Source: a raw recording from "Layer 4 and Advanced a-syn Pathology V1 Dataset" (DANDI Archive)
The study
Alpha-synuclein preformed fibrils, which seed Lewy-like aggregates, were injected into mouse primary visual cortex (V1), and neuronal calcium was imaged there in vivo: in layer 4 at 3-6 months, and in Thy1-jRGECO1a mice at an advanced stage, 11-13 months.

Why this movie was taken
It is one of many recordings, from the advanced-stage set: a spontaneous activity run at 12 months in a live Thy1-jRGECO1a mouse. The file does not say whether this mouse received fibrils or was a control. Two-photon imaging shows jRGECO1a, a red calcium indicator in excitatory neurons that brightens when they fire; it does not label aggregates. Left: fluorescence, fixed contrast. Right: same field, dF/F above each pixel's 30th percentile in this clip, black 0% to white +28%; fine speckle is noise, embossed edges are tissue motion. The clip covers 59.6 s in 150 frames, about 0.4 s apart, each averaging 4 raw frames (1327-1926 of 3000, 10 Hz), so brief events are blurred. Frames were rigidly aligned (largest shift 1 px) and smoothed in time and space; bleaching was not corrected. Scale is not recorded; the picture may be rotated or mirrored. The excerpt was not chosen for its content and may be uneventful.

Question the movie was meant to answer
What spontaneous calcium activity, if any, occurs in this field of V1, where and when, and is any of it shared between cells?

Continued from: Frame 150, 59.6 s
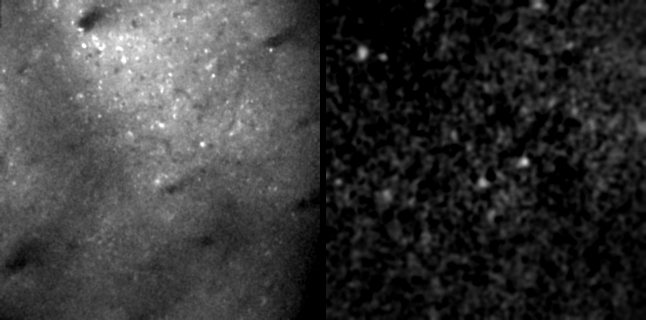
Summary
Excitatory neurons in this cortex fire without a stimulus. Each burst admits calcium that brightens jRGECO1a, and pumps and buffers then clear it, while the neuropil pools signals from many unresolved axons and dendrites. For most of the minute, a few compact sites, probably somata or neurites, brightened in overlapping, changing sets, and several did so repeatedly. Shared episodes were most plausible at 1.2-1.6 s, 18.4-20.0 s (scattered sites with staggered onsets), 28.4-28.8 s (a strong upper-right patch, gone within about 0.8 s) and 57.2-58.4 s; the same upper-right region took part in the first, third and fourth. One central site fired in bouts at about 18.4-20.8, 22.0-24.4 and 50.0-52.0 s, outlasting neuropil troughs. The clearest single cell, a ringed soma below and right of the large vessel, was active near 8.8, 19.6, 31, 44.8 and 49 s, then rose nearly 80% above baseline between 56.0 and 57.6 s and had almost cleared by 58.4 s. Neuropil also swung by about 10% either way across the whole field, with lows near 4.8-6.4, 10.4-12.0 and 42.0 s. Bright stationary points did not scale with these swings, which argues against changing illumination, and more sites were lit when neuropil was high. Shared synaptic input is therefore plausible, although tilt or focus probably contributed at times.

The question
The movie answers this partly. Spontaneous local calcium activity is very likely: the ringed neuron at 56.0-57.6 s is the best evidence, followed by the central site, which recurred in dark neuropil. Activity was scattered, mostly in the upper and central field. Some appears shared, best seen as separate sites lit together against dark neuropil at 14.4-14.8, 23.6 and 34.8 s, the staggered group at 18.8-20.0 s and the regional burst at 28.4-28.8 s. However, most sites kept separate schedules, and overlap does not show connection. A focus shift is supported at 40.8-41.6 s, where fine vessels blurred and resharpened; most other swings showed no such change, but their cause is not proven. Similar swings occur in another session of this mouse and in another mouse. With treatment unknown and aggregates unlabelled, the clip says nothing about alpha-synuclein's effect.

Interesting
1. The ringed neuron's strongest burst began by 56.0 s, just after upper-right neuropil rose at 55.2-55.6 s and before it rose again at 57.2 s. Common drive could have recruited it, or the timing may be chance. Confidence is high for its calcium rise and low for any leading role. Faster imaging over many events would test its order; stimulating that cell alone would test causation.

2. The central site fired in separate bouts, and a neighbour in the same cluster lit up at 26.0-28.0 s. Recurrence in place favours repeated firing of one cell or neurite; the neighbour, beside a small vessel, could be displacement. Confidence is moderate to high for the recurrent site and low for a hand-over. Volumetric imaging with a calcium-insensitive marker, plus targeted electrical recording, would test both.

3. Neuropil swung across the whole field, and early troughs came roughly 5 s apart, but no single period dominated the minute. Slow shared cortical activity, known to be spatially coherent in V1 neuropil (PMC5519560), is the leading guess; body movement and tilt remain rivals. Confidence is high for the swings, moderate for a neural contribution and low for a rhythm. Spectral analysis of the full run, with local field potential, vessel diameter and motion tracked together, would help.

